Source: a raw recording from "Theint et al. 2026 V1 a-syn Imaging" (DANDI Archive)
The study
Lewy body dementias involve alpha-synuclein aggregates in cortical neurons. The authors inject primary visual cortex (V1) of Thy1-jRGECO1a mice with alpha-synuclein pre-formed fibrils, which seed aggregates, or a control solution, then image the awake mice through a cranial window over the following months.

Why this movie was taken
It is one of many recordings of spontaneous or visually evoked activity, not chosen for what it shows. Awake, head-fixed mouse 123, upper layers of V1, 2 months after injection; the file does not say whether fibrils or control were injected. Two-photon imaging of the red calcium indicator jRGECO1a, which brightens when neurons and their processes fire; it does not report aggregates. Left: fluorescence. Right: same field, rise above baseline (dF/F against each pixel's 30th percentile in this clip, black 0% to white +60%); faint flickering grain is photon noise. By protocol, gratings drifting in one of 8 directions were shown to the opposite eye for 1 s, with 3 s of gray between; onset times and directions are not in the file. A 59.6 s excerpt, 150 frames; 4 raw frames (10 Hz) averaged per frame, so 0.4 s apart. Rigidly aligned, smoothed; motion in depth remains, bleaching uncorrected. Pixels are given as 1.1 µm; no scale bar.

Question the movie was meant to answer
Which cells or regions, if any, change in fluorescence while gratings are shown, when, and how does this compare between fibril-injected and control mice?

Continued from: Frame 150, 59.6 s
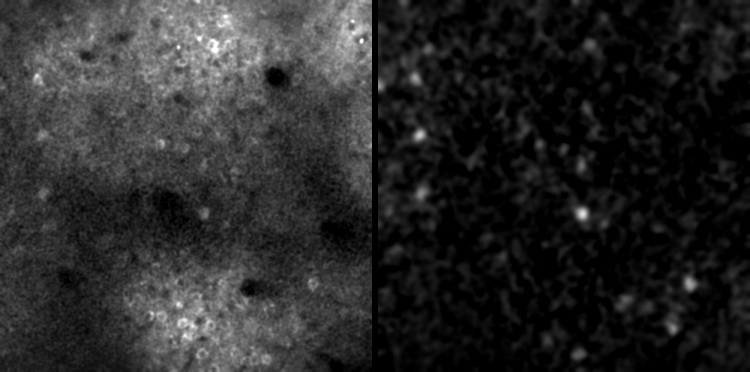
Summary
Pyramidal neurons in upper V1 fire sparsely. Spikes admit calcium, which jRGECO1a reports as a fast rise and, in Thy1 lines, a half-decay of only 0.11-0.18 s (PMC6181368). Over this minute the neuropil rose and fell on a 4.0 s cycle, the grating cycle. It swung by about 10% of baseline on average, highest near 1.2 s and every 4 s after (largest at 37.2 s) and lowest about 1.6 s later (for example 10.8, 30.8, 39.2 and 58.4 s). On this rhythm, small groups fired at different phases: a lower-patch soma with a shadowed-band neuron (2.4, 6.4, 18.4, 22.4 s); an upper-edge neuron with one below the lower patch (3.6, 7.6, 28.0, 32.0 s); and flank neurons near the neuropil peak (13.2-13.6, 25.2-25.6, 45.2-45.6, 57.2-57.6 s). Neighbouring lower-patch neurons fired in staggered order at 8.0-8.4 s, and single cells almost alone at 41.6 and 50.8 s. Shared visual input probably organises much of this; local connections, arousal or movement evoked by the stimulus may contribute. Depth movement cannot be excluded, but resting somata did not blur as neuropil rose, and fast decays do not require it.

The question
The movie shows which neurons change and when, and gives good but indirect evidence that gratings drive many of them. About 23% of the active spots are locked to 4.0 s, against about 1% at 3.6 or 4.4 s. Grating recordings from two other mice show 26-33% locked and this mouse at 8 months 10%, whereas recordings before a black screen show 0-2%. The neuropil rhythm spans the field and is stronger on the flank side; in other work V1 neuropil responds to gratings more reliably than somata (PMC5519560). Repeats missing one cycle later, as at 36.0 and 49.6 s, are compatible with direction tuning. Without onset times and directions, response latency and tuning cannot be assessed, and on- and off-responses cannot be separated. Unknown treatment allows no fibril-control comparison.

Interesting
1. Ensembles partly returned after 32 s, eight grating cycles: at least four cells of 25.2-25.6 s at 57.2-57.6 s, and part of the 13.2-13.6 s group at 45.2-45.6 s. A flank neuron just below the shadowed band belongs to both pairs. A fixed order of eight directions would predict this, and population activity in another mouse's grating recording also resembles itself most at 32 s. My confidence is moderate: here the effect rests on two pairs and is not general across the clip. Stimulus logs would test it.

2. Lower-patch neighbours fired in staggered order at 8.0-8.4 s. This could reflect shared input or local excitatory coupling. I am fairly sure of the clustering, less of the order at 0.4 s sampling. Raw 10 Hz traces compared with time-shuffled data, then single-cell optogenetic stimulation, would test coupling.

3. Compact, very bright spots sit in the corner beyond the upper vessel; the brightest varies by only about 3%, less than the neuropil. It could be lipofuscin, unresponsive jRGECO1a in lysosomes (known for this indicator, including Thy1 lines; PMC4846379, PMC6181368) or an unhealthy overfilled cell. I am sure it is stable, unsure what it is. Emission spectra and post-hoc LAMP1 and phospho-synuclein staining would distinguish these and test any link to aggregates.

